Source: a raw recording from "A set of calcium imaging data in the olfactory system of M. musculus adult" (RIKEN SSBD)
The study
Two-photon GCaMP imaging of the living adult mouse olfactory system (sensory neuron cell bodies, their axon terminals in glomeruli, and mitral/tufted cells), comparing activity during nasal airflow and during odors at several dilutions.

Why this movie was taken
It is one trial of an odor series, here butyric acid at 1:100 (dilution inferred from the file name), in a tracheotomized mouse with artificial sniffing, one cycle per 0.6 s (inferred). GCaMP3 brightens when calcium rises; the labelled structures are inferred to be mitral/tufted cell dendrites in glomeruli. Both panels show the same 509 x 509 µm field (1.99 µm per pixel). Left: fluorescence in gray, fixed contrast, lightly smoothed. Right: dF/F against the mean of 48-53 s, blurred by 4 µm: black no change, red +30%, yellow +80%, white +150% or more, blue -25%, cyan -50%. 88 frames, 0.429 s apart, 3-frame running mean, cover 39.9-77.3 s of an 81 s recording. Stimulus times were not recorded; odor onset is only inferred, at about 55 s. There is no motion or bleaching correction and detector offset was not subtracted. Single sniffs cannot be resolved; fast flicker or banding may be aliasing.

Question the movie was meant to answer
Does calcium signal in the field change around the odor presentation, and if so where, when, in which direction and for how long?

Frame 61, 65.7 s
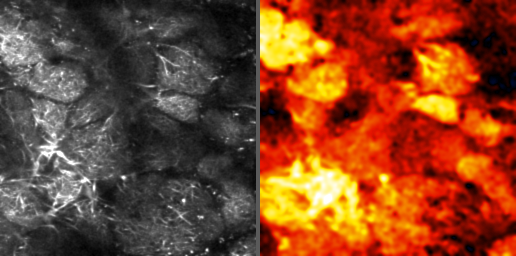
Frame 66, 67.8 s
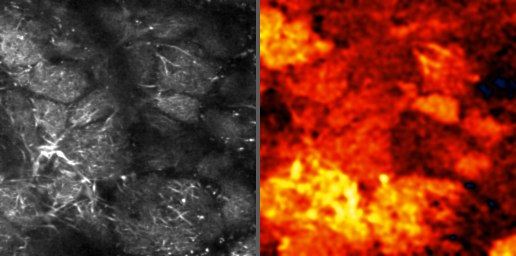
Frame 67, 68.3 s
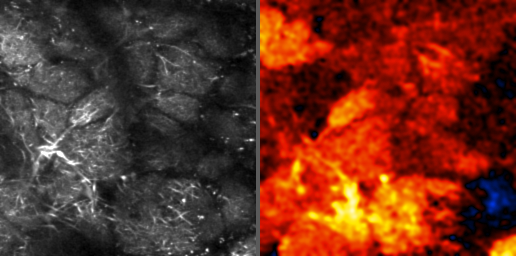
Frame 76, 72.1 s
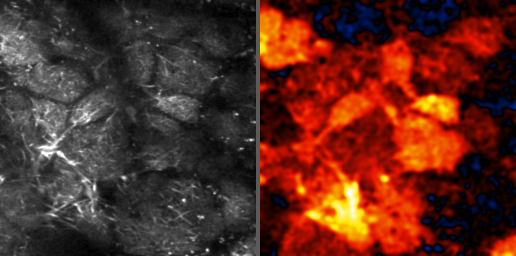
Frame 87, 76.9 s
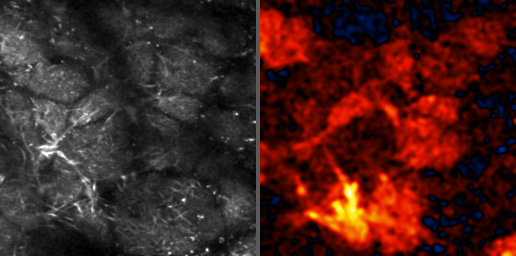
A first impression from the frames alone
The off-response map is partly the inverse of the late odor map. Seen: glomeruli that stand out as weak or dark islands at 66.6 s (streaky, dim upper, pale, field-edge) become active at 67.8-71 s, above both their late-odor and pre-odor levels, while several strongly excited ones fall at the same time. Exceptions are the bright upper glomerulus, the dendrites beside the one below the cluster, and the compact one, which shows both phases. Inference: the odor may have held an otherwise excitable set of tufts down through interneurons, so its end releases them. Loss and return of airflow drive, or delayed input from odor washout, could give the same pattern.

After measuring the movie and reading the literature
Odor-off activity is not the odor map's inverse
When a strong smell ends, 7 of 27 outlined regions of one mouse olfactory bulb brighten in all three trials, but the after-smell pattern is not the inverse of the smell pattern.

The first reader saw glomeruli that look like dark islands late in a strong butyric acid odor become active when it ends, and proposed that the off map is partly the inverse of the odor map, as if inhibition were lifted.

The inverse claim fails its own test. Absolute post-odor level is not negatively related to late-odor level in any of three trials: rho 0.35, 0.67 and 0.39 across 27 outlined regions after surround subtraction, and 0.48-0.65 on a response-blind grid. The positive relation is firm only in trial 7; bootstrap ranges include zero in the others. So the defensible statement is "no inverse", not "a proven copy".

The local gains are real. Seven of 27 regions rise above both late-odor and pre-odor levels in all three trials, and the six tested survive shifted outlines. The left field-edge glomerulus passes in only one trial. Drift is at most 0.2 pixel. Averaging over three frames cannot produce gains lasting many seconds. But weakness during odor does not predict gain: of ten regions never excited late in odor, seven do not gain consistently, while two always-excited regions do.

Release from inhibition is untested and not shown. The streaky glomerulus in trial 7 is excited throughout the odor yet still responds at offset, and the two clearly suppressed labelled glomeruli there do not rebound above baseline. One case, the dim upper glomerulus in the main movie, does go from below to above baseline. Pale and top-right regions fire at onset, fall to about baseline and fire again at offset. Suppression could do that, and so could residual odor at falling concentration acting on non-monotonic glomeruli, which are known in this output layer. Airflow changes remain possible, since small rises precede odor in some regions and trials. I lean to washout at about 40%; the weak match between the post and onset maps counts against it.

The chosen off-gaining regions lead the strong glomeruli's second rise by a median 0.6-1.3 s even after correcting for calcium decay, but individual regions overlap and selection was not blind.

Glomerular off-responses are known: 2% of responding regions in the nearest paper I opened, PMC3578271. What remains is a repeatable case in one field of one mouse. The source paper and its S4 figure could not be read. Deciding needs odor and airflow traces, lower dilutions and input imaging.

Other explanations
1. Release from interneuron suppression or intrinsic rebound (about 30%). For: pale and top-right fall after an onset peak, and islands rise first. Against: they fall to about baseline, not below it; streaky in trial 7 is excited late (+107 surround-subtracted) and still gains; 2 of 2 clearly suppressed labelled glomeruli in trial 7 do not rebound above baseline (-91 to -74; -58 to -98), nor does the left edge on average in trial 8 (-42 to -19), though it has a brief transient there. The dim upper one in main is the single case that goes from below to above baseline (-16 to +47). Suppression that only cancels excitation would not show as a dip, so this stays open.

2. Airflow or valve transient (about 20%). For: shared dip and rise, and small pre-odor rises in main (streaky 292 against about 251-260; dim upper 127 against about 110) and dim upper in trial 8 (132 against about 115). Against: no such rise in streaky in trial 8 or in pale regions in any trial; a transient alone need not last about 10 s.

3. Artefact of drift, neuropil glow or display contrast (under 5% for the main islands): drift 0.2 px or less, gains in raw signal, stable to outline shifts.

4. A real inverse relation masked by persistent strong glomeruli (about 10%): removing four gives near zero in two trials, not negative.

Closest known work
Nearest: PMC3578271 (opened). Two-photon calcium imaging of juxtaglomerular cells and glomerular regions; OFF responses verified with three odor durations; of 91 responding glomerular regions 87% ON, 11% inhibited, 2% OFF. Same: glomerular off-responses. Differs: synthetic dye, 2 s pulses, and no off-map against odor-map comparison in the passages read. Left as new: seven repeatable off-gaining regions in one mitral/tufted field, and the failed inverse test.

PMC4219419 (opened): mitral cells occasionally show off-responses; no map comparison in passages read.
PMC11908152 (opened): non-monotonic mitral/tufted glomeruli; supports washout as possible; offset not analysed in passages read.
PMC8059884 (opened): mitral/tufted suppression nearly always matched by glutamate suppression; cautions against assuming local inhibition.
PMC3610170 (opened): apparent offset responses can follow sniff bursts in awake mice; here sniffing is inferred to be artificial.
PMC4672005 (opened): adaptation and concentration act similarly on mitral/tufted responses (abstract); nothing on offset in passages read.
PMC4585128 (not opened, abstract only): habituation after 30 s odor reflects reduced input.

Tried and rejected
Step at offset against late level: rejected, negative by construction through the shared term. Inverse relation sought in raw, surround-subtracted and dF/F regions, tiles, a high-passed grid, other windows, leave-one-out and with exceptions removed: no negative rho, but bootstrap ranges include zero in 2 of 3 trials.

Timing: comparing 6 chosen regions (5 islands and the dendrites) with 6 strong ones, median lead was 0.64-1.29 s after correcting for assumed calcium decay of 0.4, 0.8 or 1.5 s. Not every pair is ordered: pale regions and dendrites overlap the strong ones, and with 1.5 s decay the dendrites in trial 7 came last. Regions were chosen after viewing, so the earlier p values (0.002-0.004) are descriptive.

Processing: display clipping, gamma (undone), unknown detector offset and 8-bit depth affect sizes, not the sign of raw gains. The 3-frame mean blurs times by about 0.4 s and cannot create a gain lasting about 10 s. The excerpt ends at 77.3 s, so full decay is unseen. The local ring may not remove all glow.

